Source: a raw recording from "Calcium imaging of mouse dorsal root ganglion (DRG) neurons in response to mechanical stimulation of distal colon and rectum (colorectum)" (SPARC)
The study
The authors keep mouse dorsal root ganglia (DRGs) connected to the colorectum ex vivo in 32-34°C Krebs solution. They image sensory neurons during distension, mucosal shear (fluid flow along the lining, 20-30 ml/min) and chemical stimuli, to characterise colorectal afferents and map them across ganglia.

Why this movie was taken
It is one of many routine recordings, not chosen for its content. It shows the L2 ganglion of a male, 18.7 weeks, zymosan group (treatment not described). The file name indicates shear. VGLUT2 neurons express GCaMP6f (brighter when calcium rises); only a small share of a ganglion's neurons serve the colon. Top: widefield fluorescence, reduced in size. Bottom: the same field aligned, showing local rise over baseline relative to surroundings (black none, white 4%), lightly smoothed in space and time. It hides whole-field changes; movement, focus shifts, debris or dust can also light it up. One frame in 12 of 2100 was kept (175 frames), so brief events may be missed. Complete recordings in this series last about 30-35 s; there are no time stamps, and stimulus onset and scale are not recorded.

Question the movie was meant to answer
Do any neurons in this ganglion change their calcium signal during mucosal shear of the colorectum, and if so, where and when?

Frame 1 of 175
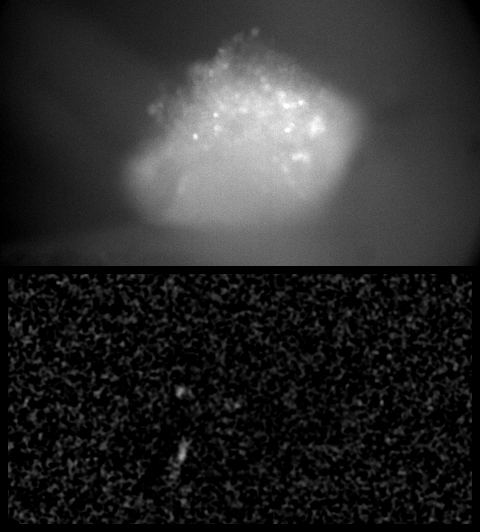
The L2 ganglion holds the cell bodies of sensory neurons, each with an axon that splits to reach a peripheral target and the spinal cord. A few innervate the colorectum, and those sensitive to shear should fire when flow deforms their endings in the lining. Spikes travelling toward the cord can also invade the soma, opening voltage-gated calcium channels; calcium then binds GCaMP6f and brightens it, fading over a second or so as the neuron clears calcium. The experiment asks which somata are recruited by shear. Zymosan can sensitise colorectal afferents in other work, but one recording cannot test that here.

Many somata are visible along one side and through the middle of the ganglion, some much brighter than others. Resting brightness mixes reporter level, resting calcium and depth, so bright cells need not be active. Most of the ganglion shows no local rise above noise. One soma-sized spot near the cell-rich margin is modestly raised, and could be a neuron with elevated calcium. An elongated streak lies along a linear feature in the cell-poor part, possibly an axon bundle or a tissue fold; its shape makes slight movement or focus shift more likely than a somatic response. Neither can yet be tied to shear, whose onset is unknown.

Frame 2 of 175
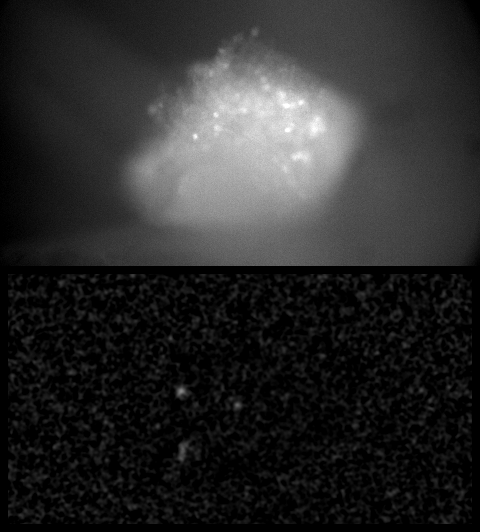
Two neurons probably hold slightly raised calcium now, while the rest of the ganglion stays at baseline. The soma-sized spot near the cell-rich margin persists in the same place as a compact, rounded rise, which favours a neuron over noise. A second compact spot stands out deeper in the ganglion, near the border with the cell-poor part. It was only a faint patch before, and the background flicker has dropped, so part of its emergence may be better visibility rather than new calcium entry. Neither spot matches one of the brightest resting somata, consistent with resting brightness being a poor guide to activity.

If this recording lasts as long as others in the series, kept frames are about 0.2 s apart, shorter than typical GCaMP6f decay in a soma, so persistence does not require continued firing. The streak has faded and shortened, which fits a small movement or focus shift settling. Spontaneous firing remains as plausible as shear.

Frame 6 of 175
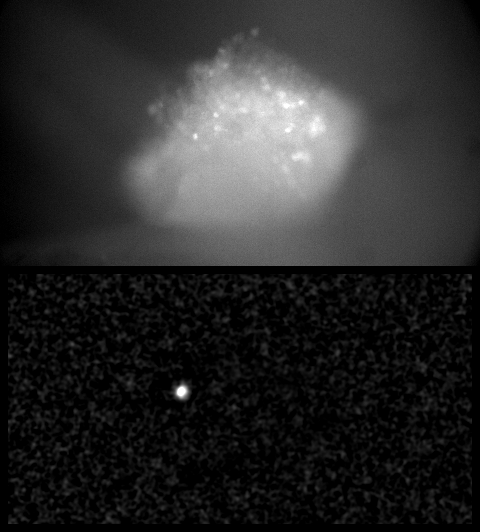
One neuron near the cell-rich margin is now loading with calcium, most likely because it is firing a train of spikes that invade its soma faster than it can clear the calcium. Its GCaMP6f signal climbs in steps in the same compact, rounded spot and clips the 4% display; the unclipped fluorescence peaks about 9% above baseline relative to its surroundings. If kept frames are about 0.2 s apart, most of the climb takes roughly half a second. In a related colorectal preparation a single spike lifts a DRG soma by a little over 3% [PMC6513768], so several summed spikes are likely. Growth at one fixed place, without a matching shift nearby, argues against movement.

The deeper spot outlasts the streak by about two kept frames, staying near its starting level while the streak drops, and then fades. Somata around it hold their position meanwhile. A small decaying transient in a second neuron therefore fits better than a shared shift, though a local focus change is possible. With one cell clearly recruited and one weakly raised, shear-evoked and spontaneous firing cannot yet be separated.

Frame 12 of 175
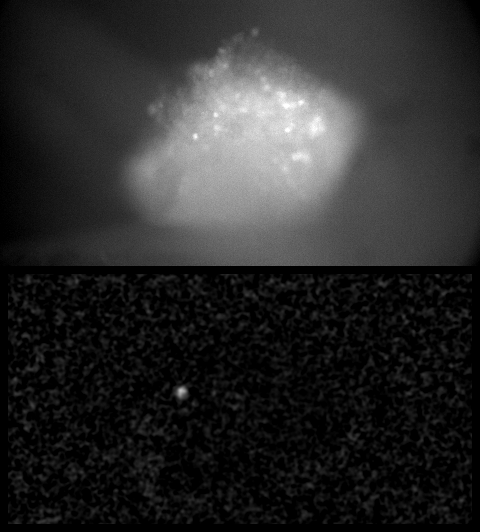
The neuron near the cell-rich margin is now clearing its calcium, so its burst has probably ended or slowed to a rate that extrusion outpaces. Its GCaMP6f signal drops below the display ceiling and dims smoothly in the same soma, with no second rise large enough to suggest a fresh burst. A quick climb followed by a slower fall supports a real calcium transient over movement. In sensory neurons generally, membrane pumps and exchangers, the ER and mitochondria remove calcium, and the indicator then releases what it holds. The unclipped fluorescence falls to about half its peak in four to five kept frames, just under a second if the assumed spacing holds. That is in keeping with DRG somata of a related preparation, where GCaMP6f usually returns to baseline within 1-2 s [PMC6513768].

A broad haze and a dark band beside it come and go in the cell-poor end. The haze is much wider than a soma, so slight movement or a focus shift is likelier than neuronal activity. The deeper spot flickers back weakly for a kept frame or so, too briefly to call a second recruited neuron, which leaves the link to shear open.

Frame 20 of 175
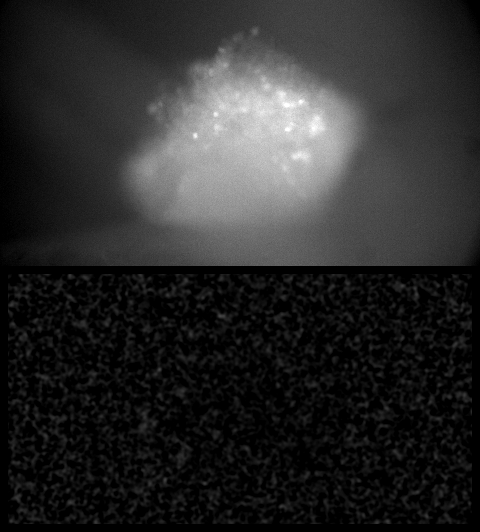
The neuron near the cell-rich margin has almost finished clearing its calcium, so its burst is over. Its GCaMP6f signal falls steadily in the same soma to barely above the flicker, dropping most over the first few kept frames and then trailing off. That takes about 1.6 s if the assumed spacing holds. With no new upward step, removal of a calcium load with little or no further firing now explains the tail better than continued spiking, though sparse single spikes could be lost in the noise. The soma is now dimmer than at the start, which supports reading its early modest rise as real calcium, probably from firing already under way.

A brief, elongated patch in the cell-poor part rises and fades, and faint patches are there again now. Their diffuse shapes fit slight movement better than a second neuron. A brief burst could be a rapidly adapting shear response or spontaneous firing; a repeat locked to flow would be needed to decide.

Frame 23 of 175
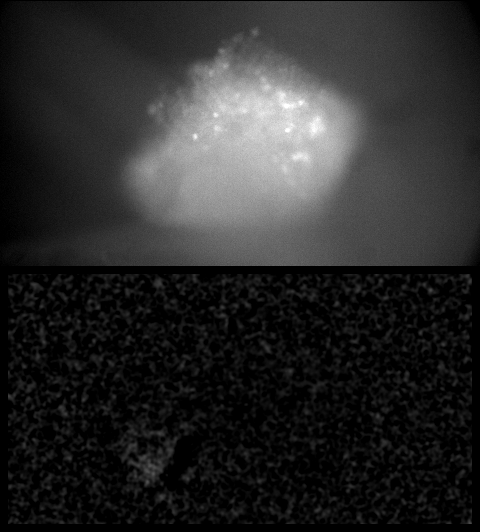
The cell-poor end of the ganglion is probably shifting or tilting slightly, rather than its neurons firing. Over about 0.6 s, if the assumed spacing holds, a diffuse rise many somata wide builds there, while a sharp-edged dark band opens beside it along the same linear feature that carried the early streak. Such a paired gain and loss is what a displaced edge or fold produces. Neurons loading with calcium would brighten as compact spots and would not darken the tissue beside them, although subtracting the surroundings can exaggerate the dark side. This strengthens the earlier reading of the streak and haze as movement.

The tissue could be tugged through its attached nerve or root, or nudged by bath flow. Starting mucosal flow might do this too, but that is a guess and cannot date the stimulus. The neuron near the cell-rich margin no longer stands out from the flicker, so its calcium is back near baseline, and no other soma is clearly recruited.

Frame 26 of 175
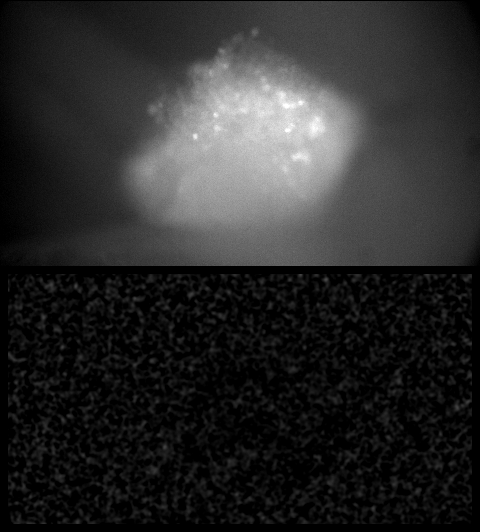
The cell-poor end of the ganglion has probably settled back to its resting position, which strengthens the movement reading. The broad rise and the dark band beside it hold for one more kept frame, then collapse together, leaving only background flicker. If the assumed spacing holds, most of that loss takes about 0.4 s, whereas the active neuron needed about 1.6 s to clear its GCaMP6f signal. Many cells unloading calcium would be expected to fade more gradually, and their recovery would not by itself erase a neighbouring loss of signal. An elastic rebound of tissue or a reversed focus shift explains both at once.

A brief displacement fits a passing tug or bath disturbance better than a lasting shift. It still cannot date the start of shear. The neuron near the cell-rich margin stays at baseline and no other soma rises, so this mechanical disturbance was not accompanied by detectable somatic firing.

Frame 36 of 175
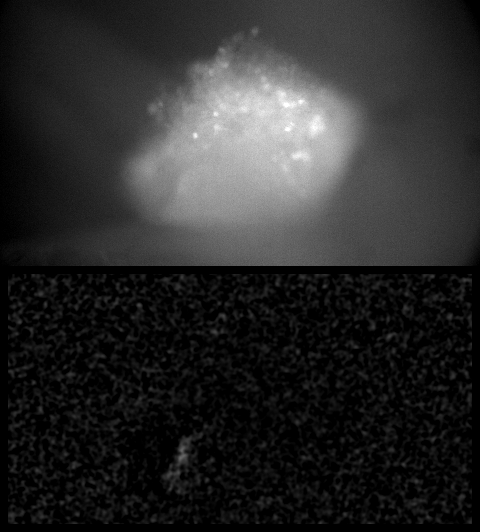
The cell-poor end of the ganglion is probably rocking back and forth, with no sign of neuronal firing there. The diffuse rise and its neighbouring dark band return for about three kept frames, then vanish. After a quieter spell of roughly 0.6 s or more, if the assumed spacing holds, the opposite pattern appears: the linear feature that had darkened now brightens as a streak, while the tissue that had brightened looks slightly dark. One fold or edge displaced first one way and then the other explains this swap, whereas calcium entering axons or somata would not.

The disturbance is therefore repeated, not a single passing tug. Pulsatile perfusion or gut movement pulling through the attached nerve could drive it, but both are guesses. Gut contraction would be the weaker one if the bath held nifedipine, a calcium-channel blocker that relaxes gut muscle, as in a related preparation [PMC6513768]. Neither dates shear onset. The neuron near the cell-rich margin shows no new burst, and faint flecks along that margin barely exceed the flicker, so repeated movement still recruits no clearly detectable soma.

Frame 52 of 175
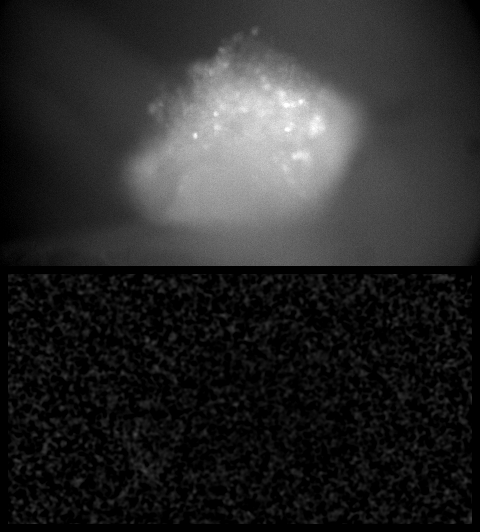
A second neuron, near the border with the cell-rich tissue, probably fires briefly, while the cell-poor end is held displaced and then released. Its compact, soma-sized GCaMP6f spot rises within about two kept frames to roughly 3% above baseline and fades over the next three or four, under a second if the assumed spacing holds. It sits exactly where the deeper spot was raised at the start, on no bright resting soma. In a related preparation one spike lifts a soma a little over 3% [PMC6513768], so one or a few spikes would suffice.

The streak along the linear feature strengthens midway, persists about 2.5 s, then vanishes within about 0.6 s, leaving a faint haze on the side that had been dark. This is a sustained displacement, not just a quick swing, perhaps from a tonic pull through the attached nerve. The spot and the streak fade together, but the spot is absent when the streak is strongest and during earlier shifts, so movement alone explains it poorly. A weaker spot beside it coincides with a bright resting soma and can be movement. The neuron that burst earlier stays near baseline, and nothing dates shear onset.

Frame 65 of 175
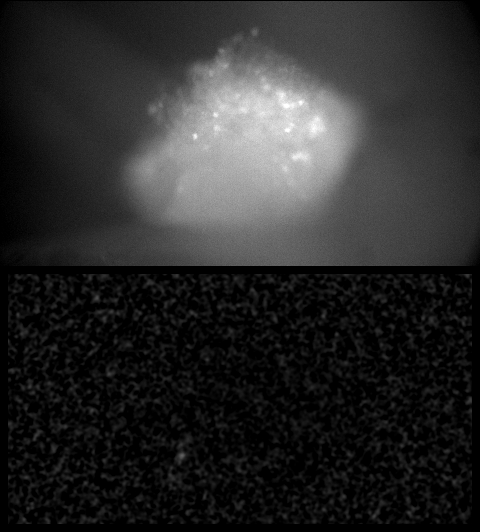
The cell-poor end of the ganglion is probably being pushed back toward its first displaced position and then released again, with no convincing neuronal recruitment. The diffuse rise and the sharp dark band beside it return, weaken, then come back and persist for a little over a second if the assumed spacing holds. Both then vanish within about 0.4 s. Calcium in a group of neurons would not repeatedly carve the same dark edge, so this supports an unevenly repeated mechanical disturbance. Gut contractions or perfusion pulses pulling through the attached nerve are possible drivers, but neither is shown.

As the band disappears, a compact spot brightens on the same linear feature, where the tissue had just been dark. Its size would fit a soma loading calcium, but its place and timing fit the fold swinging to its opposite phase better. A slow decay while the tissue stays still would favour a neuron. The neuron that burst earlier remains at baseline, so no response can be tied to shear.

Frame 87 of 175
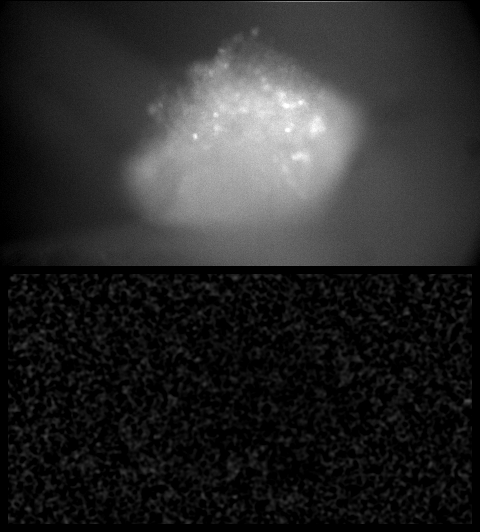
The cell-poor end of the ganglion is probably displaced several times toward the same side, with no clear sign of neurons firing. The compact spot on the linear feature does not behave like a soma clearing calcium. It lengthens into a full streak within a kept frame or two, with darker tissue beside it, and is gone in less than a second if the assumed spacing holds. Over the next three seconds or so the streak returns weakly, then strongly, then weakly again, nearly fading between. A neuron would keep its rounded outline and fade more gradually, so this settles my earlier doubt in favour of a moving fold or edge.

These are short, uneven pulses rather than the long hold seen before, so a steady pull does not explain them all. Irregular perfusion or a tug through the attached nerve could, though the driver is unseen. A faint, diffuse patch in the cell-rich tissue brightens with two of the pulses and goes with them, so shared movement is likelier than recruitment. The two neurons that rose earlier stay near baseline, and nothing yet ties their firing to shear.

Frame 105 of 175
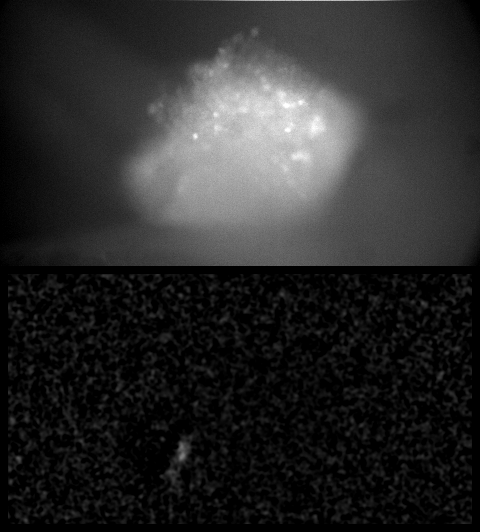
The cell-poor end of the ganglion probably swings through both extremes of its movement again, while its neurons stay quiet. First the broad rise and dark band return for about a second if the assumed spacing holds, fade, come back weakly and fade again. Within another half second the formerly dark linear feature brightens instead. That streak weakens, then strengthens as the tissue beside it darkens. Because the two patterns again alternate along one boundary, a single edge moving back and forth explains them better than separate groups of cells loading calcium.

The second phase builds unevenly this time, so the driver need not be a smooth pull: irregular gut contractions or perfusion could act through the attached nerve, though neither is visible. The neuron near the cell-rich margin shows no clear second burst, and a faint rounded patch in the cell-rich tissue barely exceeds the flicker. Its lone early burst, unrepeated through many later displacements, suggests ganglion movement itself does not readily trigger it, and leaves a shear response unproven.

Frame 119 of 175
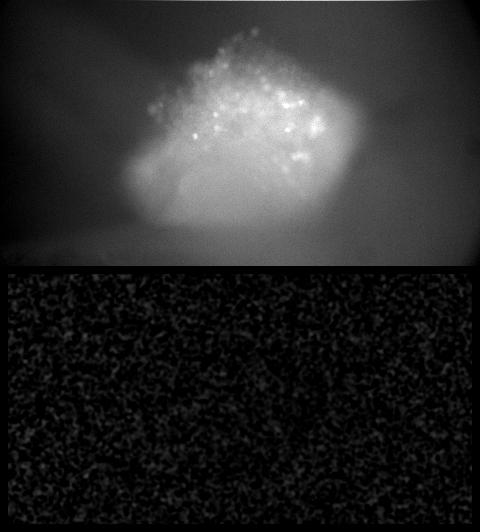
The cell-poor end of the ganglion is probably held near one extreme of its movement for about two seconds, if the assumed spacing holds, then released to rest while its neurons stay quiet. The streak along the linear feature keeps much the same shape and strength through most of the hold. The tissue beside it is darkest late in the hold, then both fade together within about a second. Axons or somata clearing calcium would not restore the neighbouring loss, so this again favours a returning edge. This is the second long hold and release, set among shorter pulses, which suggests that a slow pull sometimes acts as well, perhaps through the attached nerve.

Late in the hold a faint spot appears over a bright resting soma near the cell-rich border, then weakens as the streak goes. A spot there has accompanied an earlier hold too, as expected if small shifts move a bright cell against its baseline image, though weak firing is not excluded. The neuron that burst earlier stays at baseline, so shear recruitment remains undemonstrated.

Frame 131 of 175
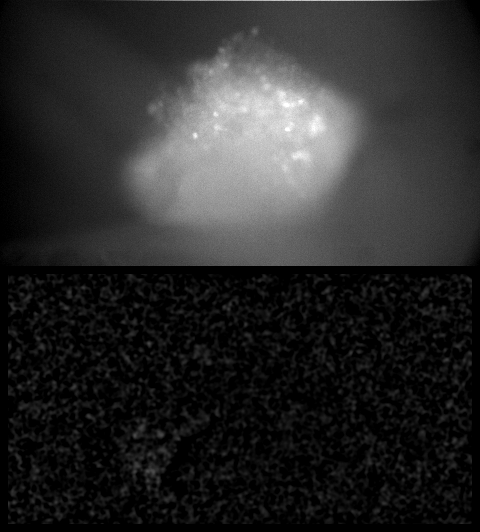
The cell-poor end of the ganglion probably rocks weakly about its resting position and then swings to its other extreme, while no neuron there is convincingly firing. Over about two seconds, if the assumed spacing holds, a weak haze with a dark edge and a faint streak take turns twice. The broad rise then returns over roughly 0.4-0.6 s with the sharp dark band beside it, both still present. The flecks inside the rise are no coarser than the surrounding flicker, so they do not identify separate somata loading calcium. The shared edge again favours displacement.

Because streak and rise appear on either side of rest, the tissue crosses its middle position rather than simply relaxing. A pull that only varied in strength would have to leave the baseline image at a middle position. The small swings come about a second apart, which would fit a pulse from perfusion, though irregular gut movement remains possible.

The neuron that burst early stays at baseline. A faint patch in the cell-rich tissue barely exceeds the flicker, so shear recruitment is still unproven.

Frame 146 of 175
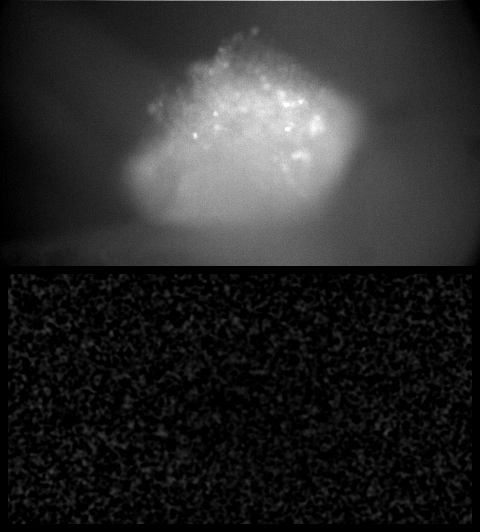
The cell-poor end of the ganglion is probably nudged repeatedly toward the same extreme and then returns to rest, with its neurons still quiet. The broad rise and its dark band nearly vanish, recur weakly, fade and return strongly, all within about 2 s if the assumed spacing holds. The last return is gone within about 0.4 s, too quick and too complete for many somata clearing calcium, since the active neuron took far longer.

The stronger moments fall about a second apart, which hints at a rhythmic push from perfusion or gut movement through the attached nerve. But no further rise comes when the next would be due, so an irregular driver fits better. The tissue also stays near rest this time, without swinging into the streak phase, so the two extremes need not strictly alternate.

The neuron that burst early stays at baseline and no other soma stands out. Repeated displacement again goes without detectable firing, leaving shear recruitment unproven.

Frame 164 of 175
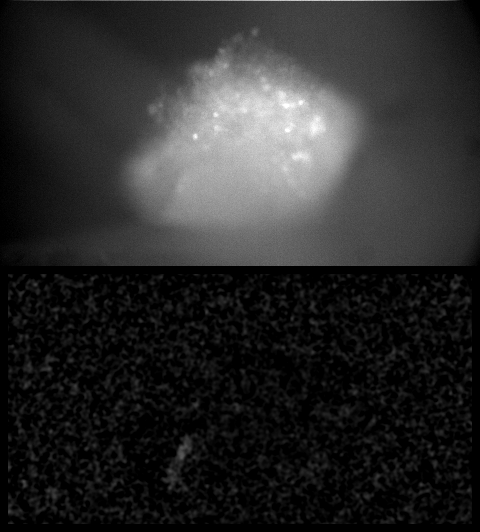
The cell-poor end of the ganglion has probably moved to the streak side of its range and is being nudged there repeatedly, while its neurons stay quiet. After a weak haze and a faint streak, the tissue returns to rest. The linear feature then brightens with darker tissue beside it, nearly fades, and brightens again in the same elongated shape. The two clear streaks are about 1.2 s apart if the assumed spacing holds, and the fading between them takes about 0.6 s or less. An edge returning to the same place explains this better than axons loading and clearing calcium.

The earlier repeated pushes had a similar spacing on the opposite side, so I would soften my preference for a purely irregular driver: a roughly one-second pulse, perhaps from perfusion, could ride on a slower drift or gut pull. Two intervals cannot establish that rhythm.

A faint compact spot is emerging near the border with the cell-poor part, where the second neuron flashed earlier. It is barely above the flicker and appears with the streak, so renewed weak firing is only a possibility. The early burst has no clear repeat, so shear recruitment remains unproven.

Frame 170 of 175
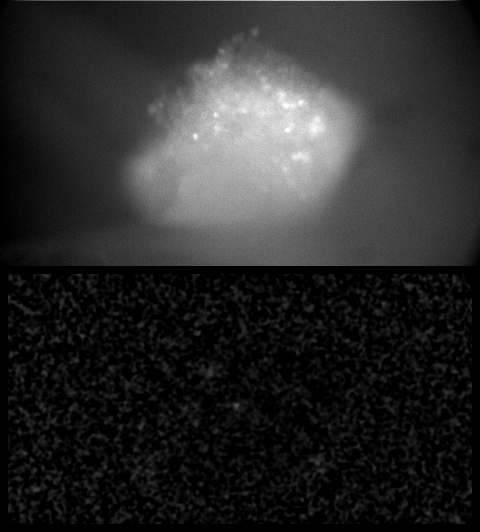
One neuron near the border with the cell-poor part is probably loading a little calcium as the cell-poor end settles. The streak on the linear feature fades to a short remnant over about 0.6 s, if the assumed spacing holds, lingers, then disappears, as expected of an edge returning toward rest. Meanwhile the compact border spot, faint while the streak was strong, persists and sharpens after the streak has gone. It sits where the second neuron flashed earlier, so renewed weak firing is a reasonable reading.

A faint, diffuse patch also strengthens in the cell-rich tissue. Patches at that same place came and went with earlier streaks, so shared movement is likelier there.

Neither clearly coincides with one of the brightest resting somata, and both are far weaker than the early burst; the border spot is only about 1% above baseline. Weak haze is also appearing elsewhere in the ganglion, so a new tilt or focus shift could contribute. A further rise or slow decay in place would favour calcium. Even then, without a known flow onset, firing could not be assigned to shear.

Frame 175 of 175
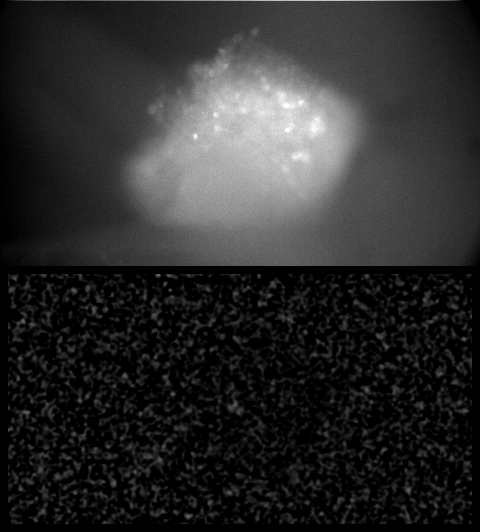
The neuron near the border with the cell-poor part probably still holds a small calcium rise as the recording ends. Its compact GCaMP6f spot stays in place through all five kept frames, about 0.8 s if the assumed spacing holds, at roughly 1-2% above baseline. Meanwhile the cell-poor end passes through a weak haze with a dark edge, then rest, then the streak. A spot caused by that movement should have changed with it, so weak firing is likelier, though a local focus shift is not excluded. The diffuse patch in the cell-rich tissue fades within about 0.4 s, as its earlier appearances did.

The streak largely vanishes in the last frame, but stronger flicker there, perhaps from less temporal averaging at the end, hides whether the neuron is clearing its calcium.

Overall, this movie shows one strong early burst without a clear repeat, and a second neuron that was weakly raised at the start, probably flashed briefly about a quarter of the way through, and rises weakly again at the end. Without a flow onset, neither can be assigned to shear.

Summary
Sensory neurons of the L2 ganglion carry spikes from peripheral targets to the spinal cord. Spikes that invade the soma open calcium channels, and GCaMP6f reports the resulting load until the cell clears it. Times assume 0.17-0.20 s between kept frames, from a 30-35 s recording; at the 100 frames per second of a related study [PMC6513768] they would be about a third shorter.

One neuron near the cell-rich margin was already modestly raised at frame 1, peaked about 9% above baseline at frames 5-6 (about 1 s), halved in four to five kept frames and had nearly recovered by frame 20 (3-4 s). The fast rise and slower fall in one soma-sized place fit a short spike train followed by calcium clearance.

A second, weaker neuron near the cell-poor border was slightly raised in frames 1-4, flashed to about 3% in frames 47-51 (8-10 s) and rose slowly again from about frame 162 (27-32 s) to the end.

Throughout, the cell-poor part showed a broad rise beside a dark band (frame 131) or a bright streak on the same line (frame 67). The boundary itself moves sideways, by up to about two-thirds of a soma's width, while the cell-rich tissue barely moves sideways, so displacement explains these patterns better than firing. Most somata showed no detectable change.

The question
The movie answers this partly. It shows where and when calcium changed, but not whether shear caused it. One neuron near the cell-rich margin gave a convincing transient (frames 1-20) with no clear repeat. A second near the cell-poor border probably fired weakly three times (frames 1-4, 47-51 and about 162-175). The streaks and broad rises elsewhere are movement.

Without a flow onset, the early transient could be a brief shear response, spontaneous firing or the tail of earlier activity. Weak, brief or field-wide responses could be missed, so quiet somata cannot be called shear-insensitive. Repeated flow pulses with recorded onset would decide.

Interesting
1. The early burst was already under way at frame 1 and did not recur. Mucosal afferents are generally silent at rest, fire a brief burst when the lining is touched and ignore distension [PMC6288476]. This cell shows no comparable rise in a recording of the same ganglion labelled as distension, which fits that class, but ongoing activity or a response to the imaging light fits too. I am confident of the transient, not its cause. Longer baselines, delayed flow and light-only controls, in zymosan and control mice, would separate these.

2. The second neuron's spot also brightens several times at the same place in that distension recording. Intermittent firing not specific to shear, or a cell sensitive to both stimuli, would explain this. Confidence is moderate for the flash at frames 48-49, lower for the slow rises, which focus drift could mimic. Longer recordings without stimulus and with a calcium-insensitive reference would test it.

3. The cell-poor end shifts in pulses about a second apart at times and in slower holds at others, and does so in the distension recording too, so the movement is not specific to shear. Perfusion might push the tissue; sparse sampling could disguise a faster pump rhythm. Gut contractions might pull through the attached nerve, but nifedipine, which relaxes gut muscle, was in the bath of a related preparation [PMC6513768]. I am fairly sure of movement, unsure of its driver. Recording gut pressure while pausing perfusion would distinguish them.

